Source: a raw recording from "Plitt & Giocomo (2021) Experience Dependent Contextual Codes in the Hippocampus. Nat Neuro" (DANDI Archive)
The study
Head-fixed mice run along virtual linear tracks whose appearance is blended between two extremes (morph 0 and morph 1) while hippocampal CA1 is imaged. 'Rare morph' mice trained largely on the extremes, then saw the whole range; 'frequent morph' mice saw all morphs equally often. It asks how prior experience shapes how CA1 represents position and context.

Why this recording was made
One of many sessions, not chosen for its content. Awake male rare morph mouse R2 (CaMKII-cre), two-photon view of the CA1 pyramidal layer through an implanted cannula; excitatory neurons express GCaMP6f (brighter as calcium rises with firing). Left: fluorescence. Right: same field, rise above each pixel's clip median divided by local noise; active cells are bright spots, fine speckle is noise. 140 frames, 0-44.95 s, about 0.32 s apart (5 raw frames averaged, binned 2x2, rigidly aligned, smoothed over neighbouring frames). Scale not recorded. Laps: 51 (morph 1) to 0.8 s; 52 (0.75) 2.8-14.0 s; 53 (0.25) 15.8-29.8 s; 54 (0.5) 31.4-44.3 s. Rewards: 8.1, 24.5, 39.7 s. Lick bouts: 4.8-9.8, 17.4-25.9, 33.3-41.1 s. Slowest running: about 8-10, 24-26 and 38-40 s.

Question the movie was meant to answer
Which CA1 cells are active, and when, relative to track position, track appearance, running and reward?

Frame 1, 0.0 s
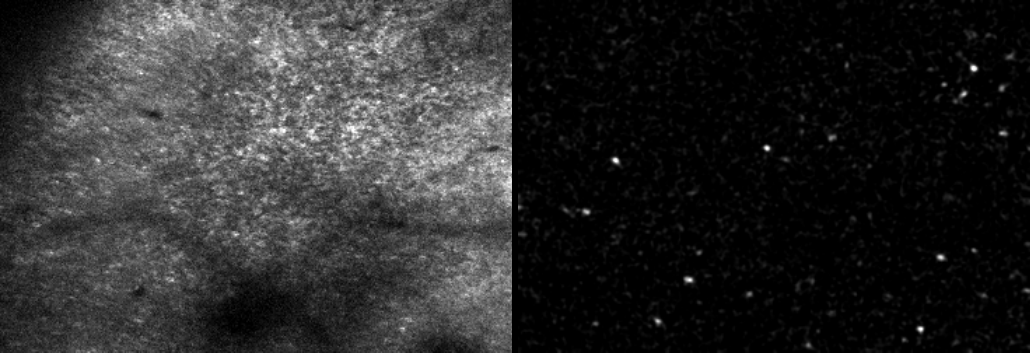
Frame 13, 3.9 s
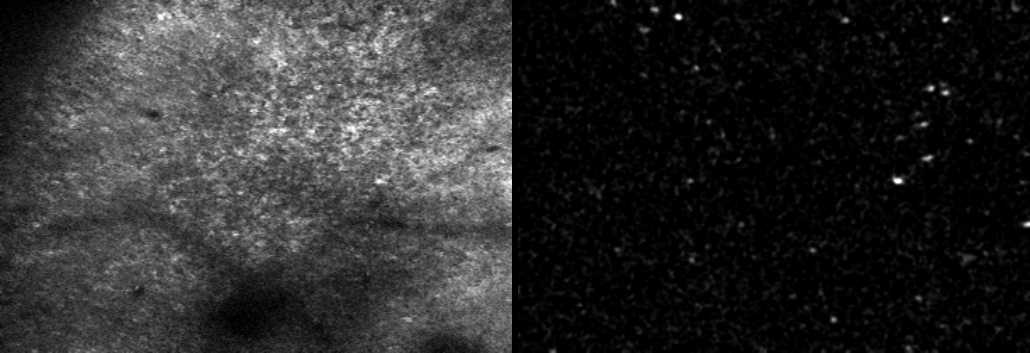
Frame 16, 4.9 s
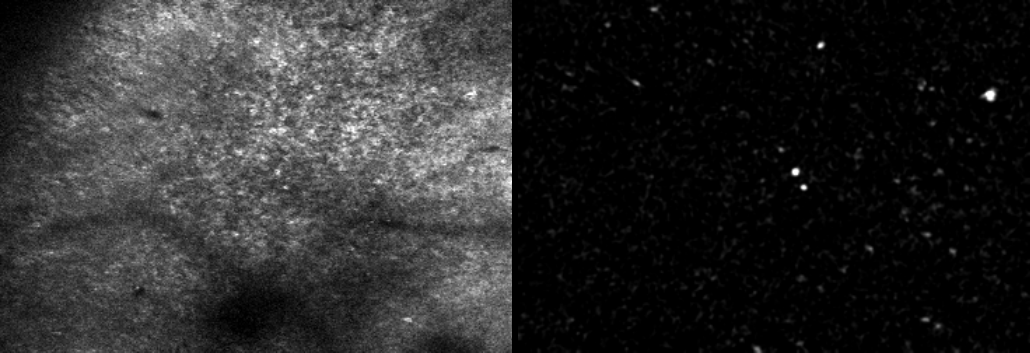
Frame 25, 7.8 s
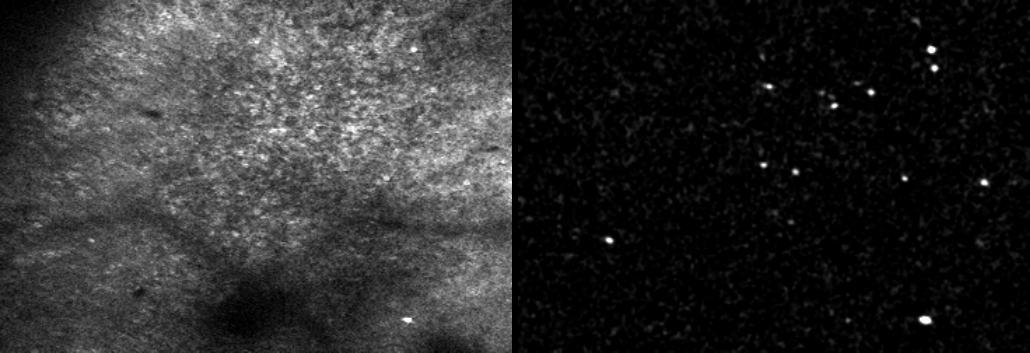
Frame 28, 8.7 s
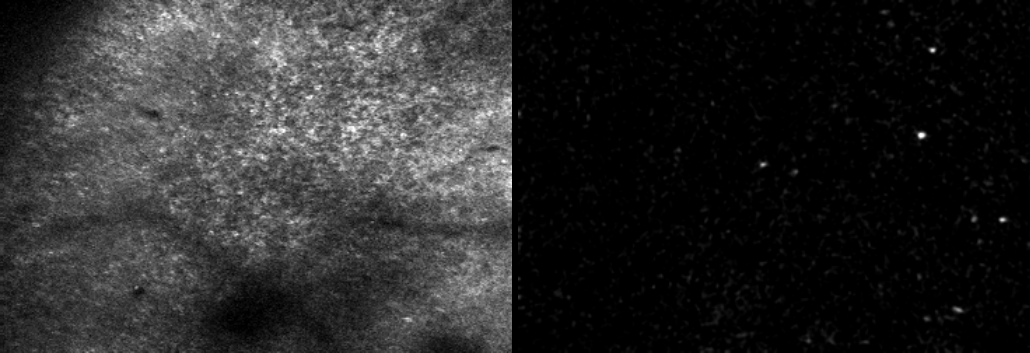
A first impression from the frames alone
CA1 uses one map for 0.75 and the midpoint blend and another for 0.25, with one intervening lap and no visible settling period. Seen: many cells from lap 52 fire again at similar places on lap 54 (large right-field spot, lower-right cell, late upper cell), while lap 53 uses mostly other cells. Measured earlier: position-aligned population correlation is 0.28 for laps 52-54 (chance below 0.04) and 0.07 or less for lap 53 with either, except over the first 50 cm. Known: the study was built to test whether rare-morph training gives discrete context representations, so the split itself is expected. The less expected part is that the network leaves and recovers a map across consecutive laps. Inference: an attractor-like choice is made within the first tens of centimetres and then held. The exact midpoint falling on one side may reflect the mouse's prior or recent laps (51 and 52 were both on the high-morph side).

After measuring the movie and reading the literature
Midpoint track shares one neighbour's CA1 cell sequence
Over three consecutive laps in one mouse, many hippocampal cells that fired on one blended track (0.75) fired again at the same places on the midpoint blend but mostly not on the lap between (0.25), except near the start, and the match vanished around the reward stretch.

The decisive tests cannot be run here: one clip holds one midpoint lap, and nothing can be said about bimodality or the effect of preceding laps. The nearest test, same-side laps of 0 and 0.25 in this mouse's other session, went against a simple two-map rule: 3 of 64 cells re-fired and the maps did not correlate.

Within the clip the observation is real. Of 34 cells peaking at 50-250 cm on the 0.75 lap, 19 fired again at the same places on the midpoint lap and 3 on the 0.25 lap between them. Population maps correlate 0.33 for 52-54 and 0.05-0.06 for pairs with lap 53. Choosing spots by activity sharpened this contrast. With spots from the mean image it is 0.24 against 0.07-0.10, and beyond 50 cm the lap-53 pairs are small but above chance, 0.06-0.07. So lap 53 is mostly, not wholly, different, and I withdraw a claim that it shares fewer cells than chance. Brightness and image position are steady, and drift would favour neighbouring laps.

The laps begin alike and separate within roughly 25-50 cm. Morph 1 and 0 laps in the other session do the same, and other mice keep the start of two virtual tracks correlated after training. The absence of a settling period may therefore be a shared start followed by familiar cues.

The match is not continuous. It is absent at 275-375 cm and returns to 0.54 at the end; 7 of 46 cells re-fire there against 12 of 22 later. Different stopping places looked like the reason, but in R3 two laps rewarded at the same place lose their match too, 0.01 against 0.54 before. Less repeatable firing during slowing and reward is likelier, but untested. 'Held' is not shown.

An attractor choice, a steep sensory response and ordinary lap variability all remain possible. R3 shows that the measure finds repeats (0.14-0.36), while F5's two morph-0 laps showed none, and a frequent-morph pair, 0.5 and 0, correlated at 0.25.

The source paper was not readable, but the study was built for this question, and abrupt CA1 change near a morph midpoint is established. What remains is one clear example across one intervening lap, plus a reward-stretch dip that would need the whole session to interpret.

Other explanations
1. Steep sensory response without a network choice: lap 54 simply looked closer to 52. Per-lap visual deviations are not in the record. Not excluded; about 0.4 as contributor.
2. Early attractor choice, then held: divergence is early and no lap-53 excursion exceeds about 0.1 at 57-250 cm of lap 54; the continuous 'held' part is not shown because the match is lost at 275-375 cm. With unselected spots, 53-54 reaches 0.32 in one bin at 300-325 cm, possibly shared pre-reward cells. About 0.25.
3. Recent laps: lap 53 did not carry over; otherwise untestable with one lap. About 0.1.
4. Ordinary lap-to-lap instability: F5's same-morph laps and R2's same-side laps also differ. Unlikely for 52-54 but possible for lap 53; about 0.2.
5. Speed or licking: alignment by time gives the same split; not fully separated. About 0.1.
6. Imaging or processing: smoothing joins neighbouring frames only and cannot link laps 52 and 54 across 53; drift would favour neighbouring laps. Choosing spots by activity did inflate the contrast (0.33 against 0.05-0.06 falls to 0.24 against 0.07-0.10) but did not create it. The common median baseline could slightly lower correlations. Clip excerpting cannot create the match but prevents any claim about the session.

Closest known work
Nearest opened: PMC9065029 (Keinath 2022; passages read). Mouse CA1 maps resemble the nearer familiar environment, with an abrupt change near the morph midpoint. Same result; differs in open-field exploration, one environment a day. Left as new here: only that the match is seen within one intervening lap, in one example.
PMC5758554 (review; passages read): Wills 2005 abrupt and Leutgeb 2005 gradual morph results, in rats.
PMC11964937 (Sun 2025; passages read): two similar virtual tracks become near-orthogonal in CA1, with track beginning and end still correlated and a separate stationary, mostly reward, activity cluster. Covers the shared start and perhaps the reward loss; no blends.
PMC7282808 (Sanders 2020; passages read): hidden-state theory; cites the Plitt and Giocomo preprint for a similar result.
PMC5575492 (abstract only): model of near-immediate map switch with flickering.
PMC12229899 (searched by terms): reward-relative CA1 code; nothing on morphs seen.

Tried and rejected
Below-chance cell sharing with lap 53: withdrawn, selection artefact. Different stopping places as cause of the reward-stretch loss: weakened by R3. Reward-aligned shared ensemble: 52-54 reaches 0.24-0.25 about 3.5-4 s after reward against a null of 0.213, others below null; R3 at most 0.07. Lap 54 resembling 53 at 300-340 cm: up to 0.10 with selected spots (bin null 0.09-0.12), 0.32 in one bin with unselected spots; unresolved. Position offset for laps 39-40: none within 150 cm helps. Lap 40 as morph-1 map: 0.10-0.16 in a few bins, 6 of 81 cells. Start match as leftover between-lap activity: survives removing those cells. Flickering: not resolvable at 0.32 s with smoothing.

